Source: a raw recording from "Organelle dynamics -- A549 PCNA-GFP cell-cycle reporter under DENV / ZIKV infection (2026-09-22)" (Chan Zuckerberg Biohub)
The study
Live human lung adenocarcinoma cells (A549) with endogenously tagged PCNA-GFP, a cell-cycle reporter of S-phase DNA replication foci, were left uninfected (well C2) or given dengue (C3) or Zika virus (C4) at MOI 5, and filmed on a combined label-free and light-sheet microscope. There are 28 fields per condition, one well each; 70,000 cells were seeded per well.

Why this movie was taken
It is one dengue field of a systematic collection comparing infected and uninfected cells, not chosen for what it shows; it may be uneventful. Left panel: PCNA-GFP fluorescence (white). Right panel: label-free phase of the same field, one plane. 0.227 µm per pixel; 91 frames, 30 min apart, from 3 to 48 h after infection; virus was added before filming began. No channel shows which cells are infected. Fluorescence is a projection that may not span the whole cell depth, shown with gamma 0.55 and fixed contrast; the brightest parts can saturate. Bleaching, drift and focus are uncorrected. Fields of one well can overlap, so they are not independent replicates.

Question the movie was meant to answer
How do the PCNA signal, cell cycle and cell shape behave over time in cells exposed to dengue virus, and does this differ from uninfected or Zika-exposed cells?

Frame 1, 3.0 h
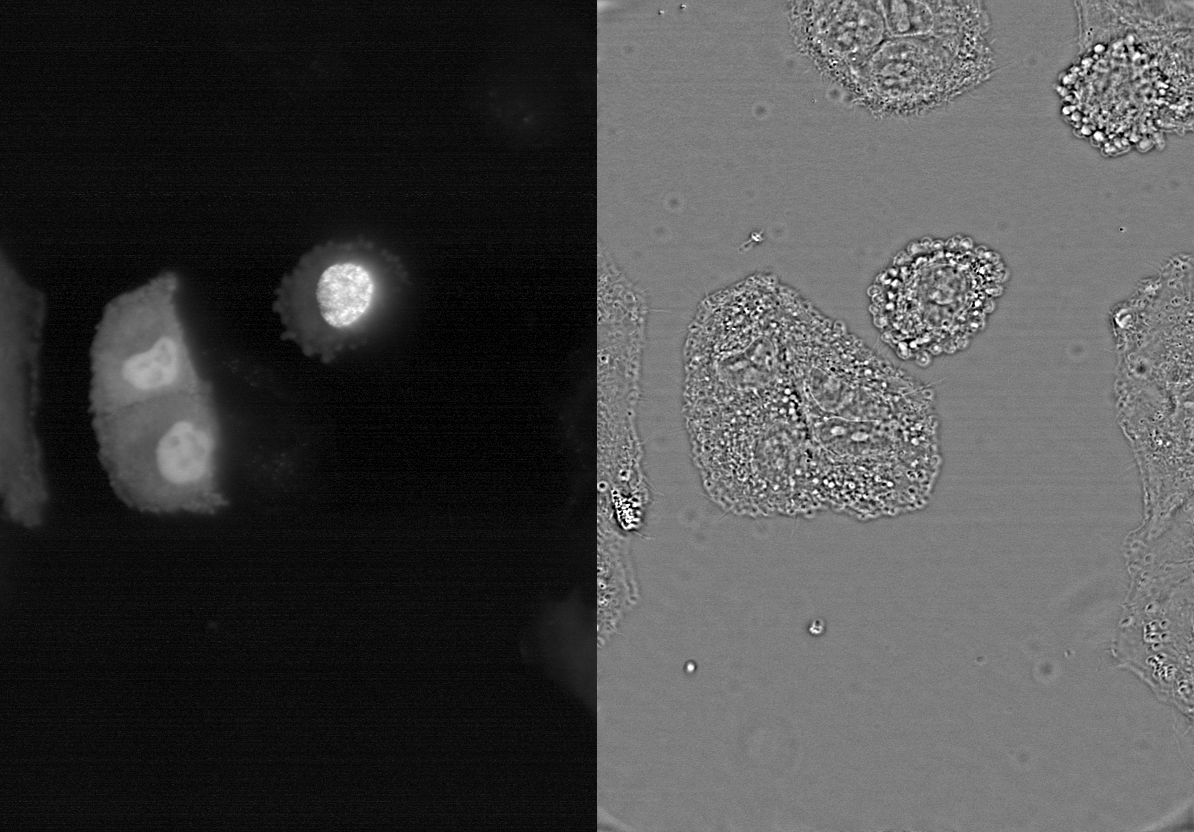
PCNA is the sliding clamp that holds DNA polymerase on its template, so these A549 cells report their own cell cycle. In G1 and G2 PCNA-GFP is spread through the nucleoplasm, while in S phase it gathers at replication foci. Dengue copies its RNA on ER membranes in the cytoplasm, so any effect on this nuclear machinery would be indirect, through stress, antiviral signalling or death. At 3 h, entry and first translation are probably under way, but nothing here shows which cells are infected.

The cells are sparse, in small islands with free space to spread or divide. In the central island, two adjoining cells hold smooth nuclear PCNA with dark nucleoli and considerable cytoplasmic signal, which fits G1 or G2 rather than S; they may be sisters. Their two neighbours are clear in phase but almost dark in fluorescence, so probably carry little or no tagged PCNA, and their cycle cannot be read.

The compact cell beside the island has intense, granular nuclear PCNA, consistent with active S phase, though near-saturation blurs the pattern. Its margin is covered in blebs, as is another rounded cell near the upper islands. That could be incomplete spreading or stress; an intact replicating nucleus argues against advanced apoptosis.

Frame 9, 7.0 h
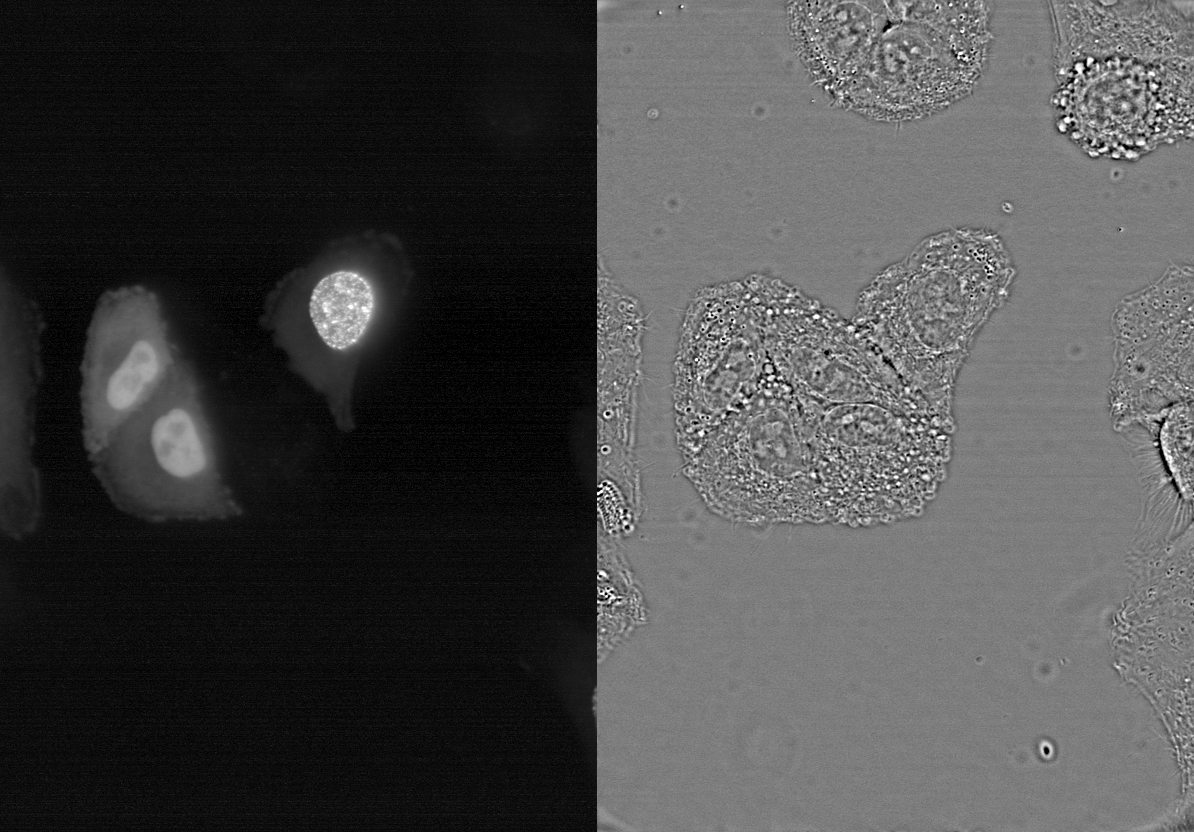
The blebbed S-phase cell keeps replicating its DNA while it spreads and joins the island. Its PCNA changes from dense granules to more distinct, coarser foci, and around 5 to 5.5 h some of them ring a nucleolus. This fits a move from early toward mid or late S, when perinucleolar and other heterochromatin is copied, although sharper focus in a flattening nucleus could contribute. Its blebs mostly smooth out, and between 5.5 and 6.5 h it flattens against the dim neighbours and begins extending a tail along them. Cortical actin has probably re-gripped the membrane as adhesions formed, so the blebbing was reversible and not death.

The two smooth-nucleus cells shift against each other but show no foci, so they remain in G1 or G2. The other blebbed cell has flattened only partly.

At the far margin, a cell rounds up between 6.5 and 7 h, leaving retraction fibres. Mitotic entry is likely, but its chromosomes are not visible. None of this points specifically to dengue.

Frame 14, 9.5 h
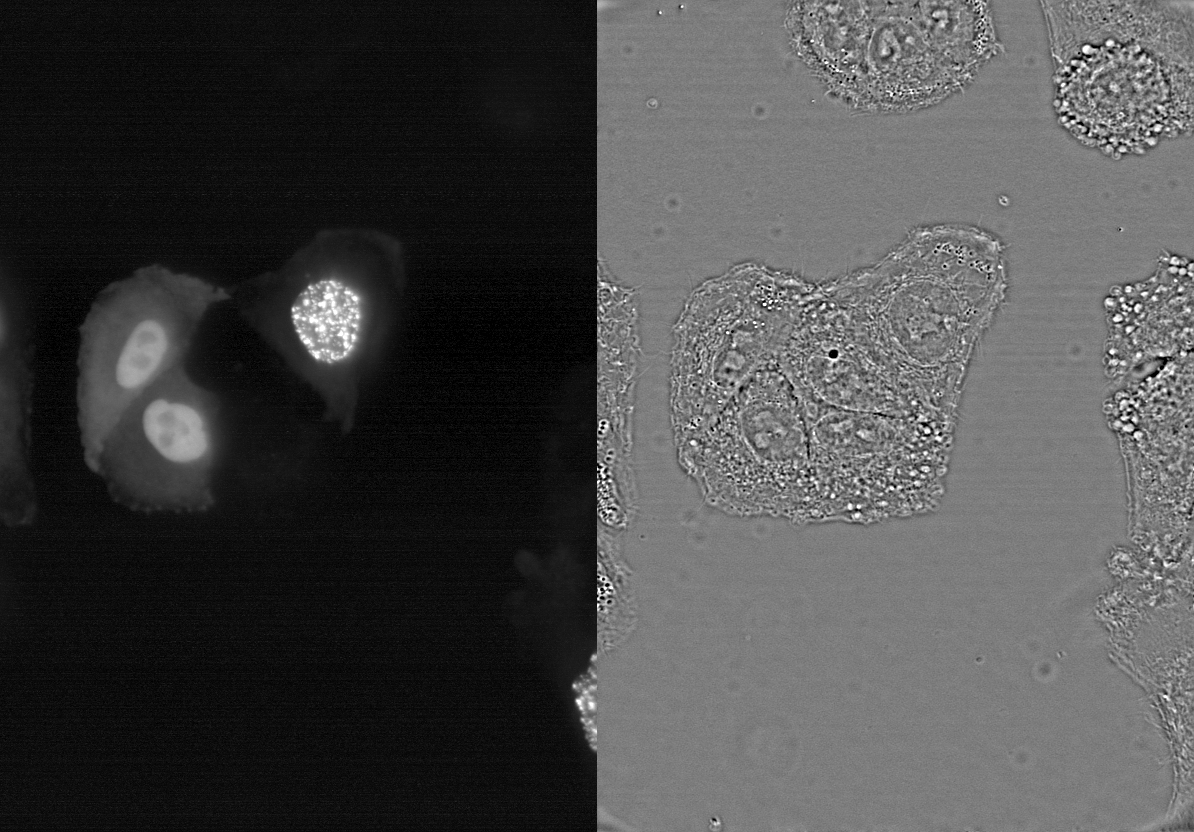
The replicating cell moves deeper into S phase. Its PCNA foci become brighter and more widely separated by dark nucleoplasm, as expected when replication shifts into clustered, heterochromatin-rich domains in mid to late S; saturation limits finer staging. It also extends a process from 7.5 h, and by 9 h the upper smooth-nucleus cell has sent one out to meet it along the edge of a dim neighbour. This probably reflects actin-driven protrusion and new adhesions, so the island becomes more continuous. The smooth nuclei still show no foci.

At the far margin, the cell rounded at 7 h is replaced by blebbed cytoplasm at 7.5 h and a spread cell by 8 h, which strengthens the mitosis reading. Another rounds at 9 h, and by 9.5 h blebbed lobes flank a cleft, probably cytokinesis, though the field edge hides the full daughters. A second S-phase nucleus comes into view farther along that margin. Cycling therefore continues here, whatever these cells' infection status; the upper blebbed cell remains unresolved.

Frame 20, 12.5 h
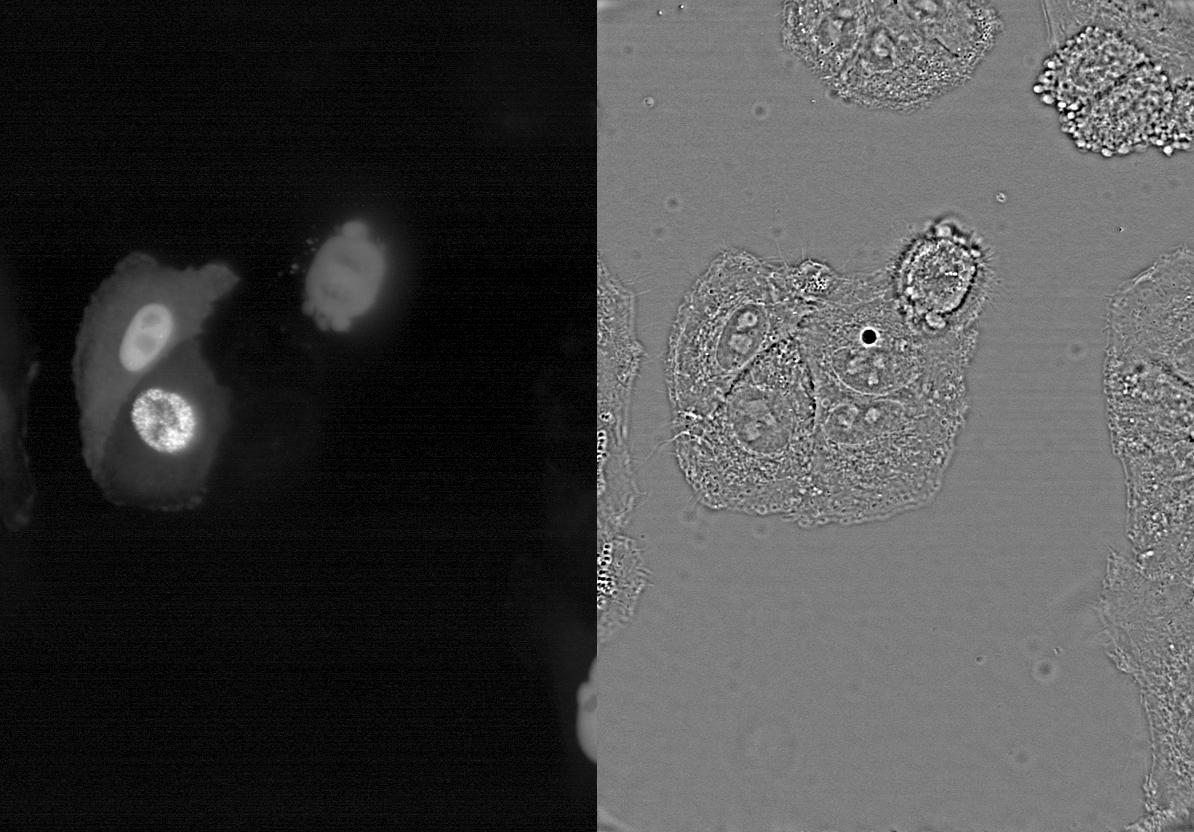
The replicating cell finishes S phase and enters mitosis. Its PCNA foci thin to a few large sites by 10.5 h, and by 11 h the clamp is almost wholly nucleoplasmic, as expected when the last domains are copied and PCNA unloads. After an apparent G2 of only about 1 to 1.5 h, its nucleus indents at 12 h. By 12.5 h the cell has rounded, the nuclear envelope has broken down and PCNA fills the cell. Two faint dark bands between blebbed poles suggest separating chromosomes in anaphase.

The lower smooth-nucleus cell begins S phase between 10.5 and 11 h, so it had been in G1. Its fine foci brighten while the upper cell still shows none, so if they are sisters, their S-phase entry is staggered.

The unresolved blebbed cell rounds smoothly by 11.5 h and is cleft by 12 h, strongly suggesting division rather than death. The S-phase nucleus at the far margin also loses its foci. The cycle is thus running at several stages after dengue exposure, though these cells may be uninfected.

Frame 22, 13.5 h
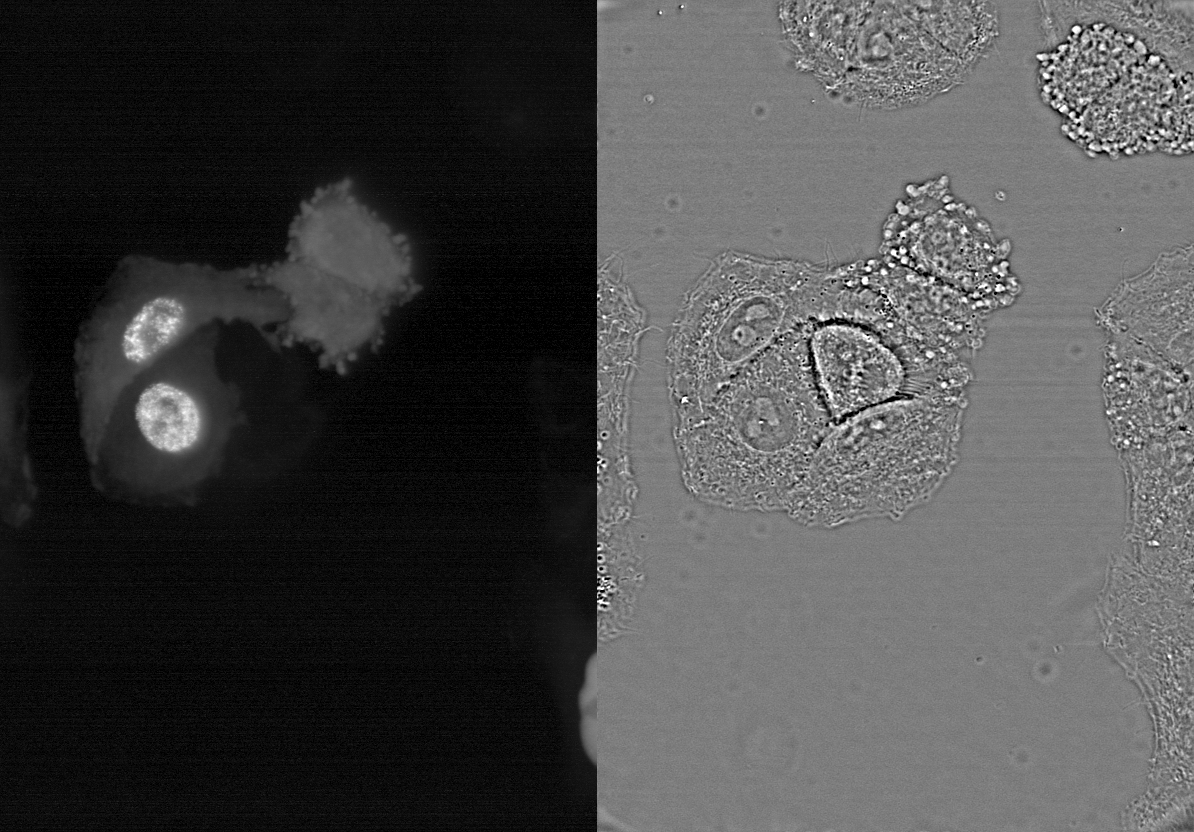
The dividing cell completes furrow ingression, which confirms the mitosis. By 13 h a deep cleft separates two daughters of similar size, and by 13.5 h they are flattening with blebbed margins, as the contractile cortex probably relaxes and adhesions re-form. PCNA is still mostly diffuse through both, with only a slightly brighter central area in the upper daughter, so nuclear re-import has probably just begun. A final bridge could persist unseen.

The upper smooth-nucleus cell switches abruptly into S phase: its even nucleoplasmic PCNA becomes many fine foci between 12.5 and 13 h. It was therefore in G1, and it trails its neighbour by about 2 h, a plausible spread for sisters. The neighbour is still replicating.

The upper dim cell rounds up between 13 and 13.5 h, leaving fibres against the lower dim cell. Mitotic entry is likely, though without PCNA signal its chromosomes cannot be followed. Division and replication thus continue, with no sign of dengue-linked arrest in this island.

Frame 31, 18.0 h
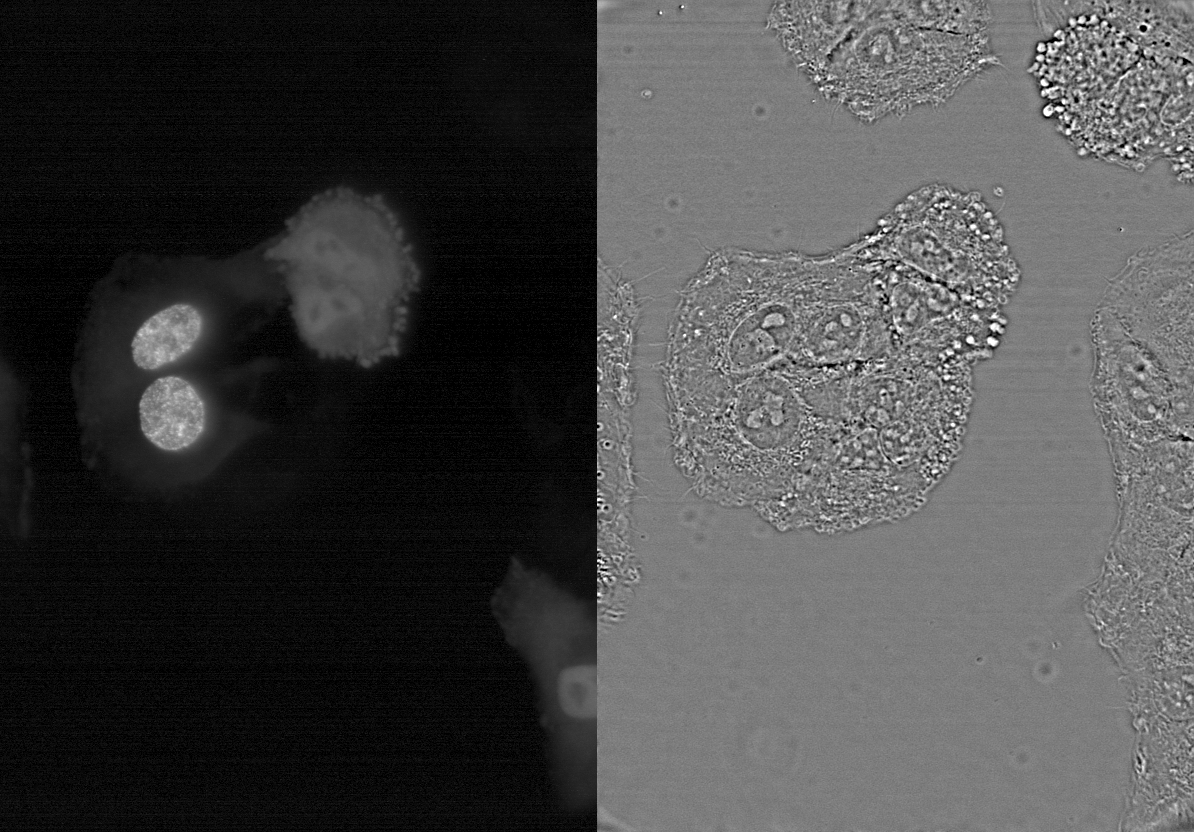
Both dim cells complete mitosis, one after the other, which fills the island. The upper one, already rounded, becomes lobed and cleft at 14 h. The lower one rounds by 15 h, is cut into two bodies by 15.5 h, blebs at 16 h and is flattening by 16.5 h. Extra nuclei with distinct nucleoli now lie among the neighbours, though crowding prevents a firm count.

The second S-phase cell at the far margin also finishes its cycle. Its PCNA has been smooth since 11 h, and it rounds on PCNA-filled retraction fibres at 15 h and gives two spreading bodies by 15.5 to 16 h, each with a small focus-free nucleus. That G2 lasts about 4 h, so a second cell with readable PCNA passes from S through division into G1.

The earlier mitotic pair re-enters interphase. Nuclei with dark nucleoli take shape, but PCNA stays only modestly above the cytoplasm and forms no foci, as expected in early G1. Margins still bleb at 18 h.

The two neighbours keep replicating, about 5 and 7 h into S, without sparse late-S foci. Their dimmer signal at 18 h appears within one half-hour in both nuclei, too abruptly for bleaching, so it is probably focus or exposure. There is no visible arrest.

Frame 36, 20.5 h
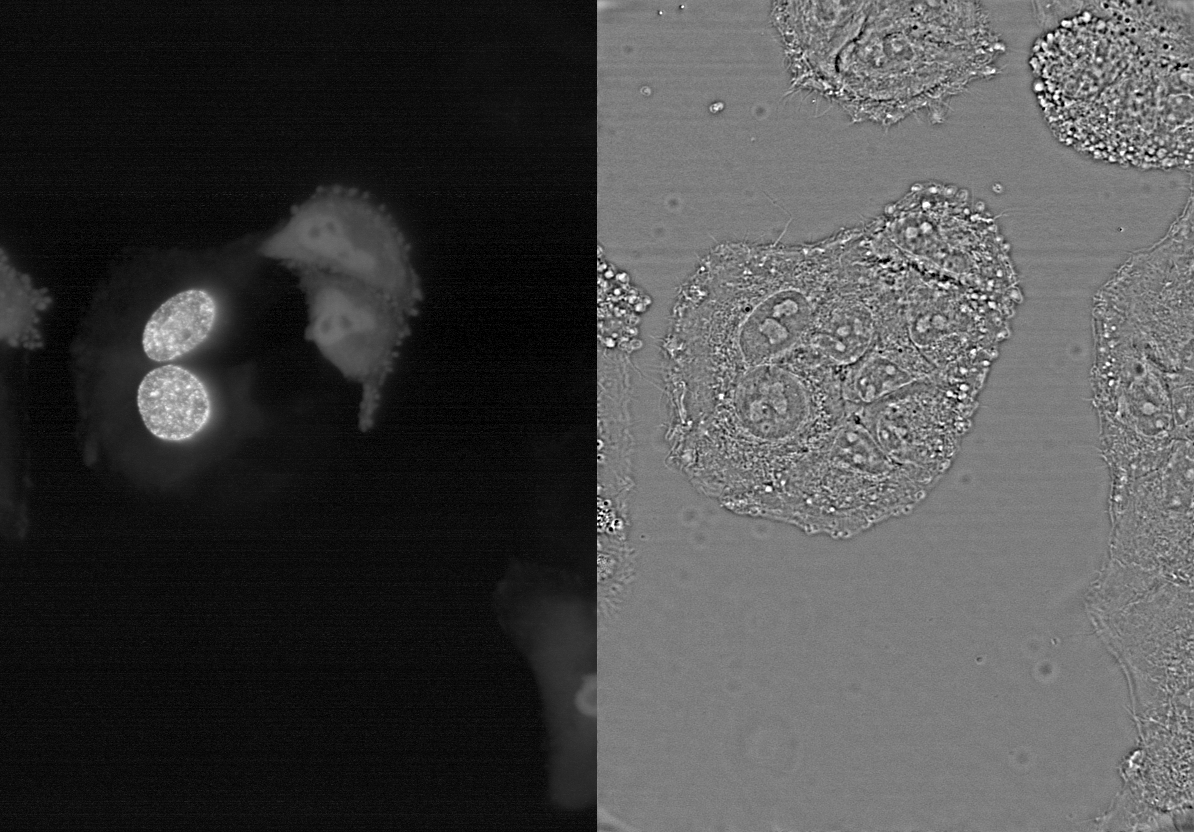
The two replicating neighbours move deeper into S phase. Their PCNA foci become more discrete, and some line the lower nucleus's rim from about 19 h, consistent with mid-S copying of peripheral heterochromatin. The nuclei swell as they copy DNA, from about 160 to 215 µm² in the upper and 205 to 255 µm² in the lower since 13.5 h, while their cytoplasmic PCNA fades, so the clamp is probably being drawn into or made for the nucleus. At roughly 8 and 10 h into S, neither has the sparse, large foci of the first cell's late S. Their brightness at 18.5 h matches that at 17.5 h, so the dip at 18 h was an imaging effect.

The mitotic pair flattens and separates, with a clearer boundary by 19 h. Nuclear PCNA now stands out modestly around dark nucleoli but remains focus-free, so both are still in G1 about 7.5 h after cleavage. The lower daughter extends a tail along the island edge, probably by protrusion and adhesion.

Four compact nuclei now resolve among the dim cells, which confirms both divisions. At the far margin, a cell leaves PCNA-containing retraction fibres at 19.5 h, rounds by 20 h and blebs by 20.5 h, probably another mitosis, though partly out of view.

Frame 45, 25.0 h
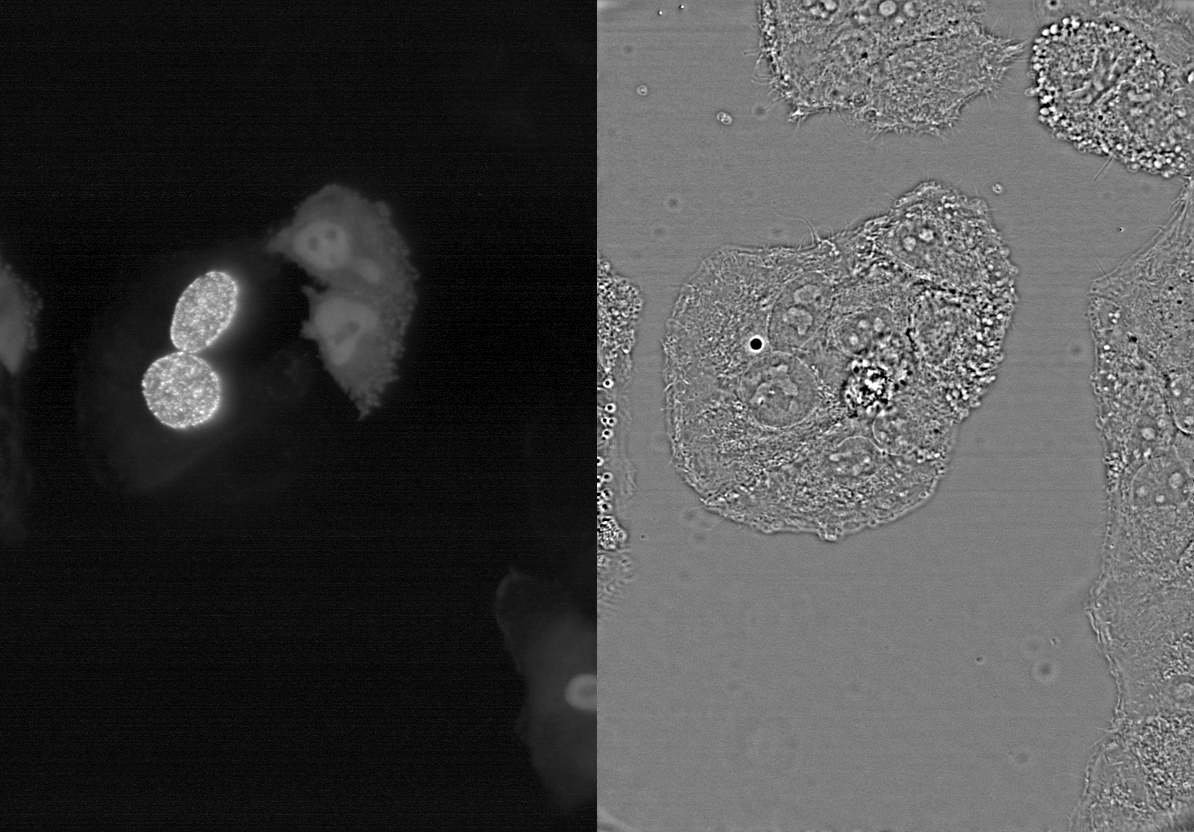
One of the four recently born dim cells probably dies by apoptosis, the first convincing death here. Its site looks ordinary at 23.5 h, erupts into coarse blebs by 24 h, and by 25 h is a compact, granular mass wedged between intact neighbours, as caspase-driven actomyosin contraction would produce. A second mitosis is unlikely only 8 to 10 h after its birth, and no daughters follow. Dengue, a division defect or imaging stress could each have triggered it.

Division continues at the same time. A spread cell of the upper island rounds onto a fringe of retraction fibres at 24.5 h and has spread again by 25 h, most likely a rapid mitosis.

The two replicating nuclei remain in S about 12 and 14 h after onset, with discrete and rim foci but no sparse late pattern. That is long beside HeLa cells, which take about 7 h (PMC3447815), but uninfected fields of this experiment contain S phases of about 13 to 21 h, so it is no sign of a virus effect. A dense round inclusion enlarges beside them from about 22 h, probably a lipid droplet or vacuole.

The G1 pair gains nuclear PCNA contrast but no foci. The upper daughter's nucleus carries a lobe drawn out from its rounded part.

